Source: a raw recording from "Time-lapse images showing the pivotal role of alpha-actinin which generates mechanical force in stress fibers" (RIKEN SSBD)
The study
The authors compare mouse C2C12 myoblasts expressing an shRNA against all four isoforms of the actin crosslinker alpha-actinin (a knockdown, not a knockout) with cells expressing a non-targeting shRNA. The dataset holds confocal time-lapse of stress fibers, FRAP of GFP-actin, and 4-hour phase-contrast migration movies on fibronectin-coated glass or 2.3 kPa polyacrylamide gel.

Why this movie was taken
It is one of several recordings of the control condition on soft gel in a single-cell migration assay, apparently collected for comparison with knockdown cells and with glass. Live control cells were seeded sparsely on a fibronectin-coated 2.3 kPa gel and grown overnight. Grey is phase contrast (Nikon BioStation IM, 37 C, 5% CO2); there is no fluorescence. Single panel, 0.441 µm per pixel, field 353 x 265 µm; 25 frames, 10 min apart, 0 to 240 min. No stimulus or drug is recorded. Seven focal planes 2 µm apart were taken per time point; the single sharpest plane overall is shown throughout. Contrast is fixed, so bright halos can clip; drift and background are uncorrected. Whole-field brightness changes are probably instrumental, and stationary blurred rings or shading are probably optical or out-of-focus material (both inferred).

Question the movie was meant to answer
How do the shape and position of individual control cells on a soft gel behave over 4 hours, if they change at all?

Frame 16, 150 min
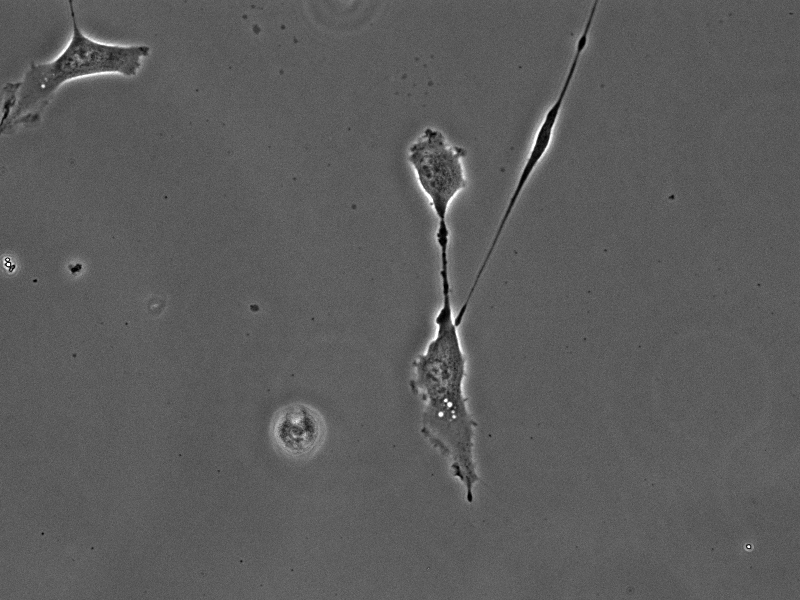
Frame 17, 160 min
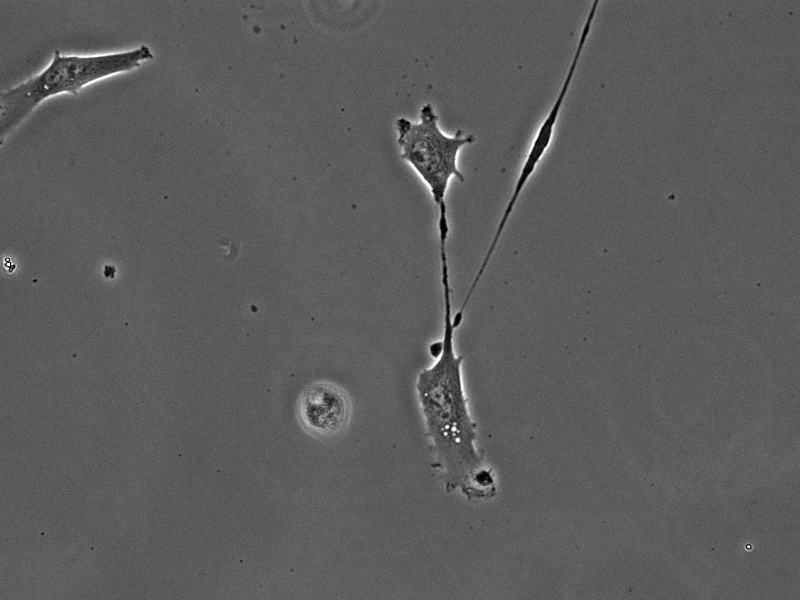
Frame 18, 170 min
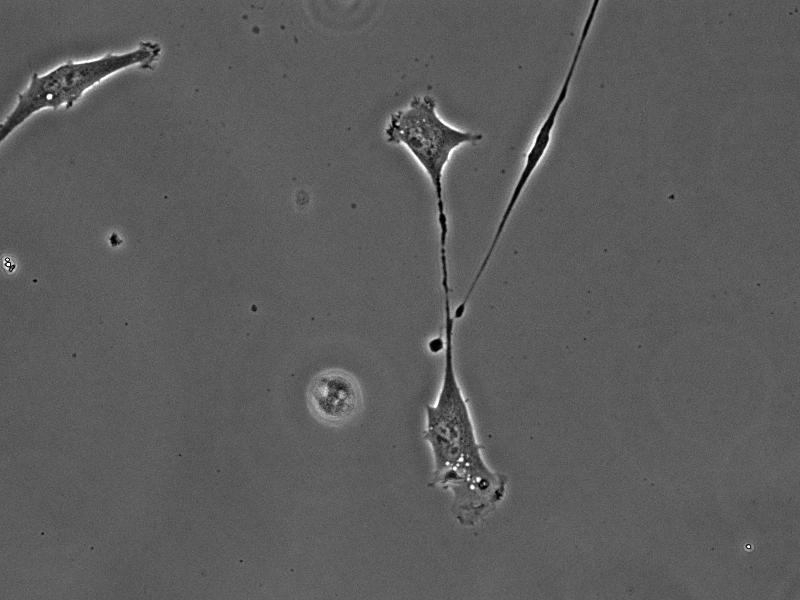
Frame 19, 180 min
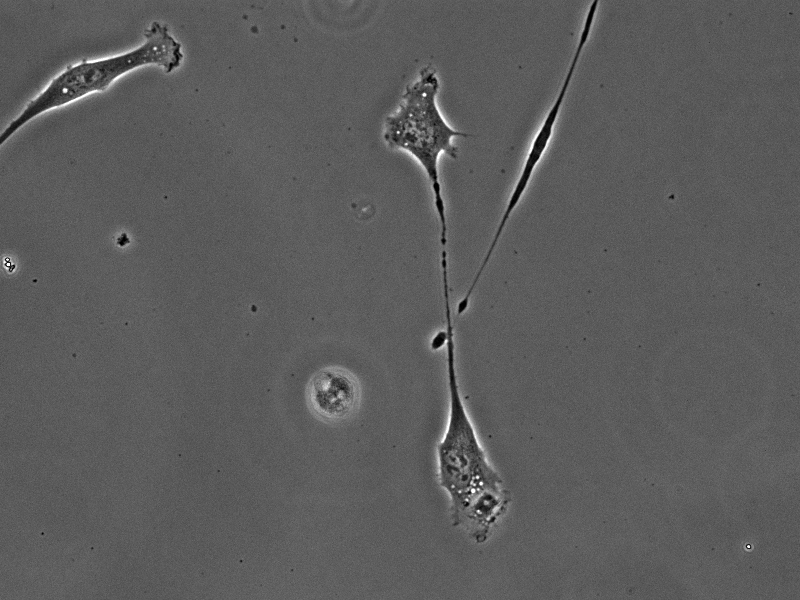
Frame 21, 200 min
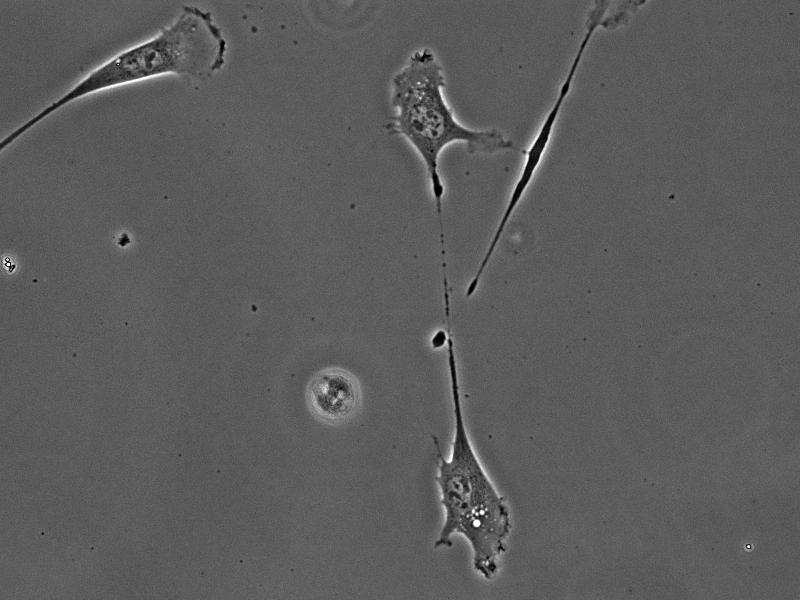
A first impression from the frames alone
The intercellular tether pearls into separate beads on a thread, then about 90 µm of it vanishes within one interval. Seen: a continuous strand at 140 min becomes beaded at 150-180 min, then a row of small dots at 200-210 min whose spacing widens as the cells separate. By 220 min the trail is gone, leaving a knobbed stub and a knob at the tail tip, and no clear row of dots stays on the gel. Known: membrane tubes can pearl when tension outweighs cytoskeletal stiffness. Inference: the thread has probably lost most of its microtubule and actin support before it parts and is suspended rather than adherent, so its end may be mechanical rupture and not a clean cut at one midbody. In the overlapping control recording the broad neighbour's link was gone by 160 min, so tether lifetime differs between two near-simultaneous divisions.

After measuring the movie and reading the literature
Thread between sister cells beads, then disappears
After one mouse muscle precursor cell divided on a soft gel, the strand joining its two daughters became a row of beads on a barely visible thread and was gone ten minutes later; this beading was seen in 2 of the 4 divisions examined, and its cause was not tested.

What could not be tested comes first. Whether tension causes the beading, whether microtubules and actin have left the thread, and whether it snapped or was cut all need labels, force and frames every few seconds. This recording has none of them.

What is seen is clear. A control C2C12 myoblast divides on soft gel and its daughters stay joined by a strand. It is lumpy at 140-150 min, beaded to 180 min, and a row of dots at 200-210 min with a hair-fine line still visible in places. At 220 min it has gone, with a knobbed end on each side. An overlapping recording, 0204_5, shows the same tether: 31 of 33 beads over five time points have a partner within 3 pixels, and both movies are empty at 220 min. Noise or compression did not make the dots. Each movie shows one plane of seven, however, and phase halos deepen some gaps, so a shared focus or halo contribution is not excluded.

Some measurements do not favour the simple story. Bead spacing was 9.8 µm at 170 min, 5-6 µm at 180-200 min and 10.7 µm at 210 min: it widens only in the last interval. Darkness along a fixed stretch falls steadily, but part of that fall is a large swelling leaving the stretch. Several bead heights nearly coincide at 200 and 210 min; against gel-bound dots, the upper end shifted about 1.8 µm sideways and no beads stayed at 220 min. A few weak peaks near the old line later leave a faint remnant possible.

Of four bridges followed, two beaded: this control and knockdown 0207_12, where the thread came free at its upper end and shortened into clumps on the lower tail. The control neighbour and knockdown 0204_6 did not bead visibly. The neighbour's shorter bridge lifetime is uncertain, because a hair-fine line remains at 160 min. Thin tails that are not bridges also bead.

The best reading, about 65%, is ordinary pearling of a stretched thin process followed by release and retraction. Rupture and a cut near a midbody remain about equally likely.

The nearest paper opened, PMC5823655, reports traction-driven parting of fibroblast bridges; tension-driven pearling of cell processes is also known (PMC11900186). What is left is the beaded stage in two divisions. The likely source paper could not be opened. This is a good example of known physics and of modest interest.

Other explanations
1. Cytoplasm or organelle packets in a thread that still has microtubules or actin: about 20%. Nothing here tests it.
2. Beads fixed to the gel (adhesion remnants, migrasome-like swellings): about 7%. For: several bead heights nearly coincide at 200 and 210 min (210/210, 252/253, 282/278, 309/307) and the lower end hardly moved sideways. Against: upper end shifted about 4 px and no beads were left on the line at 220 min.
3. Focus or phase-halo effect making the dots or gaps: about 8%. One plane of seven is shown, and 0204_5 is also a single plane, so it does not rule out a shared focus effect. Halos drive some gaps below background in frames 19-20. Against: bead pattern matches across recordings, and free ends remain in frames 23-25.
Separate question, how it parted: an ESCRT-type cut beside a midbody fits pearling too. A swelling sits at the upper cell's margin by 190-210 min and 0207_12 releases at its upper end, but no midbody is marked.

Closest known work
Nearest opened: PMC5823655 (passages). Human fibroblast bridges are stretched by migrating daughters until they rupture without ESCRT, faster on stiff than soft fibronectin. Same: stretch then parting on fibronectin. Differs: cells first held in suspension until midbody proteins were lost; no beading in the passages read. What is left as new: a beaded stage before parting, in one control and one knockdown division.
PMC9730121 (opened, passages): review; bridges thin under traction and may rupture when cells migrate far apart; no pearling in the passages returned.
PMC4571092 (opened, passages): dermal fibroblasts on 1.6 kPa gel are delayed at the bridge and often become binucleate; differs, failure rather than beading.
PMC11900186 (opened, passages): tension-driven pearling at retraction-fibre junctions; cites Bar-Ziv 1999, pearling in cells with actin depolymerisation. Same physics, other structure.
PMC11347286 (opened, passages): traction of these cells.
Not opened, abstracts only: PMC11706780 axon pearls; PMC9950420 and PMC7617726 swellings on retraction fibres.

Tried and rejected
Steady widening of spacing across 170-210 min: rejected. Darkness loss as proof of drainage: rejected, the swelling leaves the measured segment. Overlap movie as a full focus control: rejected, it is also a single plane. Bead-by-bead tracking over 10 min: ambiguous, not used. First lateral null ran over cells in frames 20, 22 and 23 and was unusable; replaced by peak counts. Two drift patches were uninformative; the fixed ring was used. Control against knockdown: not compared, one beaded case each. Searches on bridge pearling found no direct match, in a limited search.

